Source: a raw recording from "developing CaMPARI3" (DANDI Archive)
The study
CaMPARI is a fluorescent calcium sensor that violet light converts permanently from green to red while calcium is high. Its fluorescence also dims reversibly when it binds calcium. To develop CaMPARI3, the authors expressed CaMPARI1 and candidate variants in mice with viral vectors and compared them by two-photon imaging of the living visual cortex.

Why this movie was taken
It is one of many recordings for that comparison. Mouse phpV12-3 (P60) carries CaMPARI1 variant 12, delivered by retro-orbital PHP.N virus; visual cortex, about 90 µm deep by the recording's name, 950 nm excitation. Visual stimulation was given, but its type and timing are not stored. Left: fluorescence, darker when calcium rises. Right: same area, fall below each pixel's 85th percentile in this clip, in noise units (1 black, 28 white), so dimming is white. The clip covers 0 to 59.6 s, the start of a longer recording, in 150 frames of 12 averaged raw frames, smoothed in time and space. It is a 172x172 px crop, placed in space and time around the clearest local dip in the authors' traces, so not a random sample. Scale unknown. Motion and bleaching are uncorrected; these, stray light or vessel shadows can also change the signal, and faint flickering mottle is noise.

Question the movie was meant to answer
Does this variant's fluorescence change during the recording, and if so where, when and how locally?

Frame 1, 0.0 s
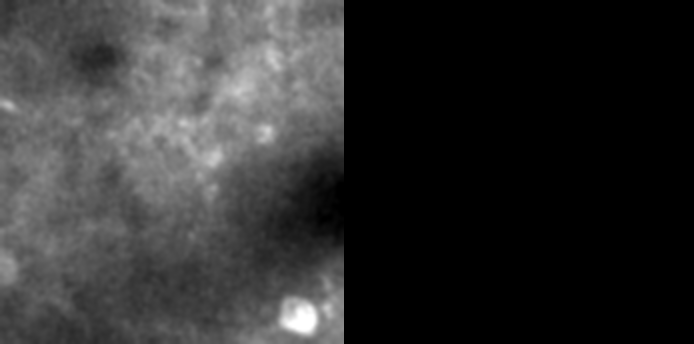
The tissue is superficial visual cortex in a living mouse, probably layer 1 or its border with layer 2, where dendrites and axons are interwoven and cell bodies are few. When these neurons fire or receive strong input, calcium enters through voltage-gated channels and NMDA receptors, then is pumped out over roughly a second or more. CaMPARI1 variant 12 joins a calmodulin–peptide calcium switch to an Eos-derived fluorophore. Calcium binding dims the green form reversibly, so activity should appear as a transient loss of light. Purified CaMPARI1 releases calcium slowly, with a half-time of about 2.4 s (0.29 per second, PMC6202339), so unless variant 12 is much faster, each dip should outlast the firing that caused it. The recording tests whether this dimming is large and local enough to follow activity in vivo; lasting green-to-red conversion would need violet light.

The sensor is well expressed: a diffuse, grainy glow fills the neuropil, brighter specks probably mark processes or boutons, and one compact, very bright body near the lower edge is probably a soma with high expression. The broad dark region beside the neuropil is probably a vessel or its shadow, and the smaller dark patch a vessel or unlabelled cell.

The dimming map is blank, but this does not show that calcium is low. Each pixel is compared with its own brightest stretch of the clip, so fresh, unbleached sensor would look undimmed whatever the cells were doing. The core of the presumed soma is also at the display's ceiling, which hides small changes there.

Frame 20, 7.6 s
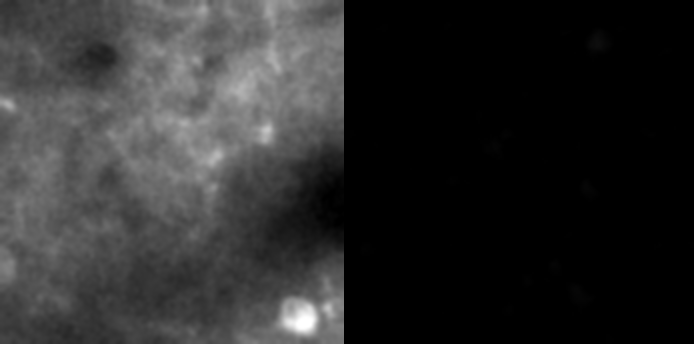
A small, faint cell in the neuropil between the dark patch and the vessel shadow gives the clip's first clear local response. It brightens slightly until about 2 s, then loses light steeply from about 3 s, ending some 15% below its surroundings by 5 to 6 s and still dim at 7.6 s. The loss is horseshoe-shaped, strongest in a rim and weaker over a duller centre, as expected for a neuron whose cytoplasm carries more sensor than its nucleus. A burst of spikes that loads the cytoplasm with calcium would do this: a fall over about two seconds, then a plateau while the slow sensor stays bound. In other mice, CaMPARI1 neurons in visual cortex dimmed by a median of about 10% at the peak of a visual response (PMC9871923). The texture of the tissue around the cell does not change with it, so a focus shift is a weaker explanation. The dimming map misses the event because its reference for each place is taken from the whole clip.

The neuropil and the presumed soma meanwhile lose light together, by about 7% by 7.6 s. So smooth and shared a decline more probably reflects bleaching or reversible switching of the Eos-derived fluorophore into a dark state than calcium.

A second small spot in the neuropil, well away from the presumed soma, dims by about 7% relative to its surroundings at 6.4 s and is already weakening at 7.6 s. It may be a briefer calcium entry in a dendrite or dim cell.

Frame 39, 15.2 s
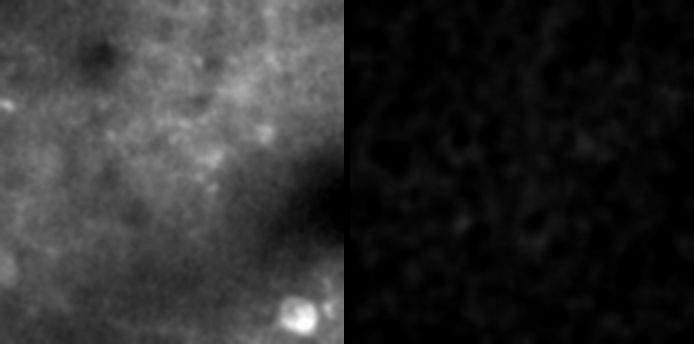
The faint cell stays dim for most of this interval, so its calcium probably stays high or is renewed before the sensor has let go. It holds about 13% below its surroundings until 11 s, rebounds by only a few per cent to a peak near 12.4 s, then falls back within a second and remains dim at 15.2 s. A second bout of firing that arrives before recovery is complete would give this shape.

The neuropil goes on losing light without a break, about another 4% between 7.6 and 15.2 s. The faint mottle that appears across the dimming map by 12.8 s is this gradual loss crossing the map's reference, not a response that starts then. The presumed soma falls in step with the neuropil; its core is still partly at the display's ceiling, so a small response there could be missed. Bleaching or dark-state switching fits this shared, smooth decline, and weak calcium entry across many fine processes cannot be separated from it.

The small spot that dimmed near 6.4 s is back level with its surroundings by 9.6 s. A dip of a few seconds that reverses fully and stays in one place is well above the noise, and suits a short calcium transient, though one such event cannot exclude a dim structure moving out of focus.

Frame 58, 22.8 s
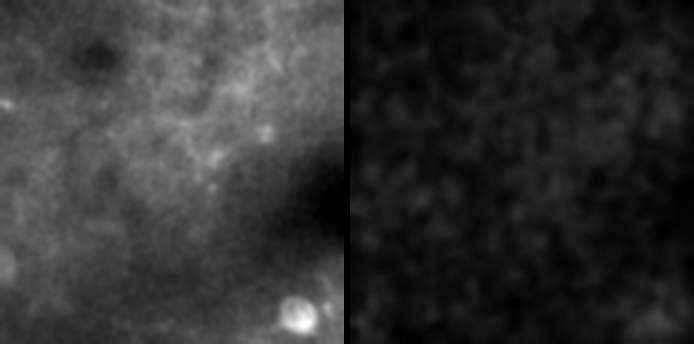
The faint cell completes its first large recovery and then responds again, the behaviour expected of a reversible calcium sensor. From about 16.4 s it regains light, slowly and then faster, to within 4% of its surroundings' level at 19.6 s. It then falls by about 10% in two seconds and is still dim at 22.8 s, at almost the same floor as before. Fast onset and slow return suit calcium entry followed by extrusion and slow unbinding; a shared floor may mean that the sensor approaches saturation. In the dimming map the recovered cell is only a small blank disc near 18 to 20 s, because its dim state lies near its reference.

The neuropil holds level from 15.2 to about 19.6 s, then loses about 4% by 22.8 s, in time with the cell. A pause followed by a fall is more than steady bleaching would give. Shared synaptic input, as from a visual stimulus, could lower the light of many fine processes while driving the cell. Blood-volume changes remain possible, but the tissue does not move measurably sideways at this moment.

The presumed soma falls with the neuropil and a little further, about 2 to 3% beyond it near 22 s. This could be a weak response of its own. Its interior becomes easier to see mainly because it drops below the display's ceiling, so the clearer texture is not evidence of a change in depth.

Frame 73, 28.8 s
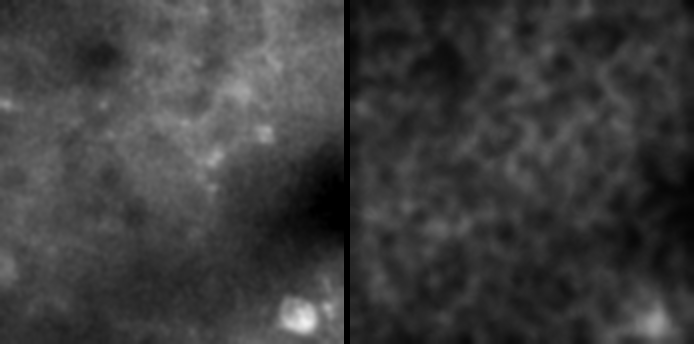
The faint cell runs through another cycle: it recovers between 23 and 26.8 s to about 4% below its first peak, then falls again by about 10% between 26.8 and 28.8 s. The round, undimmed patch that the dimming map shows at 25.2 to 27.2 s is this recovery, when calcium has probably fallen and the sensor has let go. The return of the same fast fall, about seven seconds after the last, suggests repeated drive, perhaps a repeating visual stimulus, though its timing is not stored.

The neuropil loses about 5% between 26.4 and 28.8 s, its largest rapid fall so far. It falls in step with the cell, so input shared by many dendrites and axons would explain both.

The presumed soma joins in and falls further than the neuropil, by about 8% over the same two seconds, while the bright process beside it loses only about 2%. A calcium rise in the cell body would give this difference. The neighbouring structures move by much less than a hundredth of the soma's width, so sideways displacement is too small to account for it; a purely axial shift is harder to exclude. A bright cell also makes a given fractional loss stand out in the map's noise units.

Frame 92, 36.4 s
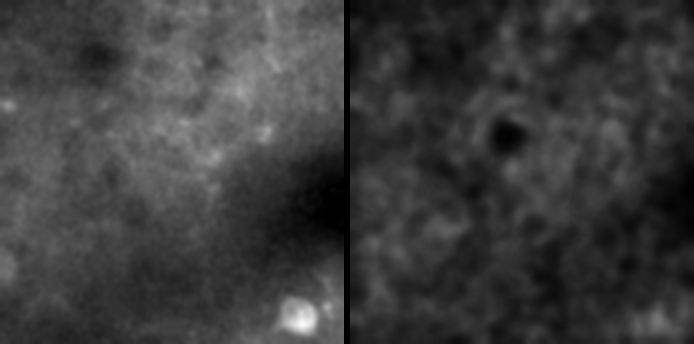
The presumed soma goes through one clear dim-and-recover cycle of its own, consistent with calcium entry followed by clearance. Its light is lowest at about 31 to 33 s, some 8% below the neuropil's course and about 11% in its core, and it is back within 1% by 36.4 s. Bleaching cannot reverse like this. The loss covers the core and both flanks, somewhat less on the side away from the adjacent process, and that process does not dim with it. Sideways movement is negligible, so calcium is the simpler reading, though a single event cannot rule out a brief change in depth.

The neuropil reaches its own minimum near 30 s, then regains about half of its loss by 35 s. The soma turns two to three seconds later, so the two do not follow one common optical factor; the soma may have gone on firing after the wider input eased.

The faint cell stays on its floor, about 15% below its surroundings, until 31.5 s. It then recovers, slowly at first and steeply after 34 s, until its level at 36.0 s almost matches its first peak. This is the compact patch that looks undimmed in the map from 34.0 s: a cell whose sensor has let calcium go. The slow start followed by a faster return would suit a sensor that first has to come out of saturation.

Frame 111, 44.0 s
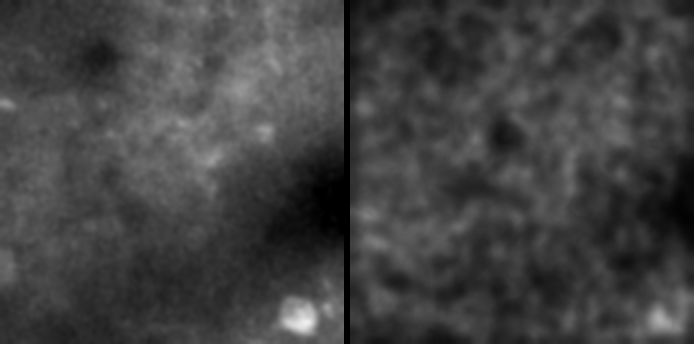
The faint cell responds again, and its own schedule is now plain. From its peak at 36.0 s it falls by about 9% in just over a second, holds near 90% of its starting level until 40 s, recovers to 96% at 42.0 s, and slips back by about 4% by 44.0 s. The large falls now number four, beginning near 3, 20, 27 and 36 s, with smaller ones near 12.5 and 42.5 s, so they come roughly every eight seconds. In another CaMPARI study, drifting gratings lasted 4 s and were separated by 4 or 8 s of grey screen (PMC9871923); a similar sequence here would explain the spacing, but that is a guess. The dip is shallower than the earlier ones, as would happen with a less preferred stimulus or adaptation. The dimming map shows the cell as merely level with its neighbours when dim, because its reference is low; in light actually lost, it falls more than they do.

The neuropil dips by about 2% around 37.6 s, partly recovers near 41 s, and otherwise continues its slow decline.

The presumed soma stays within about 2% of the neuropil's course, so its earlier event is over; its lasting signal in the map is mostly the accumulated loss of light. By 44.0 s the flank facing the adjacent process is about 6% down while the opposite flank is not. So lopsided a change is less like calcium filling the cell, and may partly reflect a very small drift.

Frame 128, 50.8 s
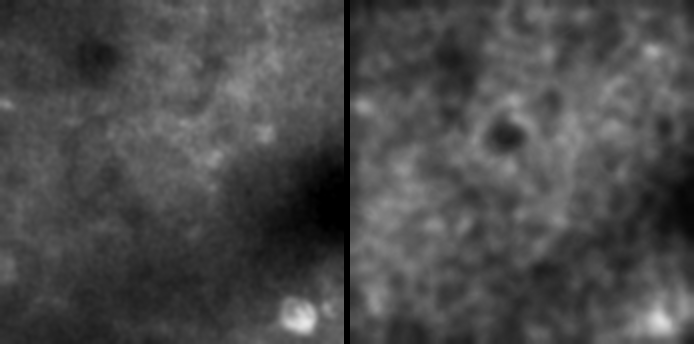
The faint cell stays comparatively bright, at about 92 to 95% of its starting level relative to its surroundings, and shows no distinct dip between 44.4 and 50.8 s. It has therefore missed or barely made the response that its earlier rhythm would predict. A neuron tuned to particular stimuli would skip some presentations, and one that had adapted would respond less; neither can be tested without the stimulus times. In the dimming map the cell looks undimmed against neighbours that have lost light steadily. The crescent beside it lies over bright neuropil at its rim, where the same fractional loss gives a larger signal in noise units.

The neuropil loses about another 3%, gradually and over most of the patch, with no event like that near 28 s.

A short, elongated stretch of neuropil dims about 4% more than its surroundings near 46.4 s. This is only a little above the noise and no process is resolved there, so calcium in a neurite is no more than possible.

The presumed soma is level with the neuropil's course near 46 s and about 2% below it at 50.8 s, again mainly on the flank facing the adjacent process. The opposite flank keeps its light, so slight drift explains this better than renewed calcium entry throughout the cell.

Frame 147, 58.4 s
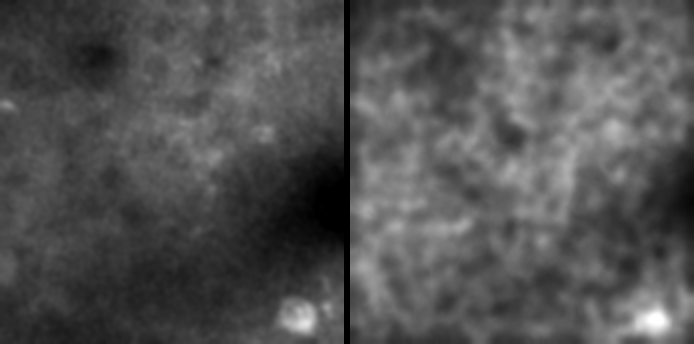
The faint cell dips once more, falling about 5% between 52.0 and 53.2 s and staying low, near 90 to 92% of its starting level, through 58.4 s. The quick onset and the plateau match its earlier responses, at about a third to a half of their size. Calcium entry during renewed input would explain it, and the cell's partial loss of contrast in the dimming map is this response.

The presumed soma looks brightest in the dimming map at 57.2 to 58.4 s, but most of that is the accumulated decline it shares with the whole patch. Its own additional fall is about 3% between 53.2 and 58.0 s, less than half of the 8% near 32 s. Its core takes part, so a small calcium rise is possible. The flank facing the adjacent process again falls most, and the tissue has drifted by about a hundredth of the soma's width over the clip, so slow movement may account for part of it.

The neuropil loses about another 2%, smoothly. A line bordering the vessel shadow and a short streak elsewhere stand out in the map, but neither is clear enough to be assigned to a neurite.

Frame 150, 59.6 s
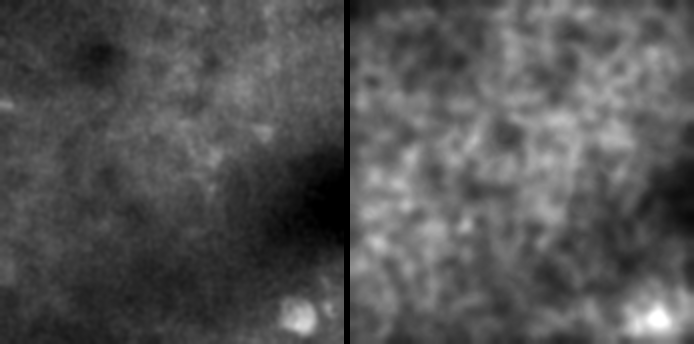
The faint cell is still in its dim state when the clip ends, about 10% below its starting level relative to its surroundings, so this last response is cut off before recovery. The presumed soma also ends about 4% below the neuropil's course. If calcium is the cause, entry is still keeping pace with extrusion, but so small a difference could also be slow drift. The grainier, sharper look of the last frame comes from less averaging at the end of the clip and does not show the tissue changing depth.

The neuropil ends about 25% dimmer than it began. Nearly all of that is a shared, slowing decline, as bleaching or dark-state switching of the sensor would give.

Over this minute the variant's fluorescence changes locally and reversibly at two cell bodies: repeatedly in the faint neuron, by up to about 15%, and once clearly in the bright soma, by about 8% near 32 s. The faint neuron's fast falls, slower recoveries and repeats, with nothing around it shifting in step, make calcium the best explanation there. Without stimulus times or a calcium-insensitive label this is well supported rather than proven.

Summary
In superficial visual cortex, spikes and synaptic input let calcium into somata and neurites, and pumps and exchangers then clear it. CaMPARI1 variant 12 dims reversibly while calcium is bound, so activity should appear as a local loss of light that recovers.

The most active structure is a small, faint cell within the neuropil, probably a neuron. It loses about 9 to 15% of its light relative to its surroundings from about 3, 20, 27 and 36 s. Each large fall takes one to two seconds; the cell stays dim for two to several seconds or longer, then recovers over several more. Smaller dips begin near 12.5, 42.5 and 52 s. The bright presumed soma has one clear event: it dims from about 28 s, is lowest at 31 to 33 s, some 8% below the neuropil's course, and recovers by 36.4 s. A smaller fall of about 3% follows after 53 s.

The neuropil loses light from the start, about 7% by 7.6 s and 25% by 59.6 s, as bleaching or dark-state switching would cause. On this decline ride dips of a few per cent, the largest at 27 to 30 s, which tend to coincide with the faint cell's. Sideways tissue movement is very small throughout.

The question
Largely answered: yes. The clearest local change is in the faint neuron, at the times above. Its loss is strongest in a rim around a duller centre, as in cytoplasm around a nucleus, and the texture of the surrounding tissue does not change between its bright and dim states. Calcium is therefore the best explanation, with a change in depth less likely. The presumed soma's dip near 32 s is probably calcium too, but it happened clearly only once. The neuropil's dips could be shared synaptic input or a blood-volume effect. The dimming map can mislead here: it accumulates the slow loss of light, exaggerates the bright soma, and shows the faint cell as an undimmed patch when it recovers, because the cell spends much of the clip dim. The stimulus is not stored, and the clip was chosen around a dip, so it cannot show how common such responses are.

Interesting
1. The faint cell's falls come about every eight seconds, and the neuropil shares a weaker rhythm of that period, stronger than expected by chance. In another CaMPARI study, drifting gratings lasted 4 s with 4 or 8 s of grey screen between them (PMC9871923), so this may be visual drive. Confidence is moderate: the clip holds only about seven cycles, and the neuropil in another recording of this mouse shows no such rhythm. The stimulus log, or the rest of this recording, would test it.

2. The faint cell's deepest dips stop at nearly the same floor, and recovery begins slowly before it speeds up. The sensor may be near saturation: purified CaMPARI1 binds calcium tightly and releases it with a half-time of about 2.4 s (PMC6202339), though variant 12 may differ. Firing that continues during the plateau would look similar. Electrical recording from such a cell during imaging would separate the two.

3. The presumed soma reaches its minimum two to three seconds after the neuropil. Its firing may outlast the shared input, or heavy sensor expression may buffer calcium and slow its transients. This is speculative. Recovery times compared across cells of different brightness, with a second, calcium-insensitive label to exclude depth changes, would test it.

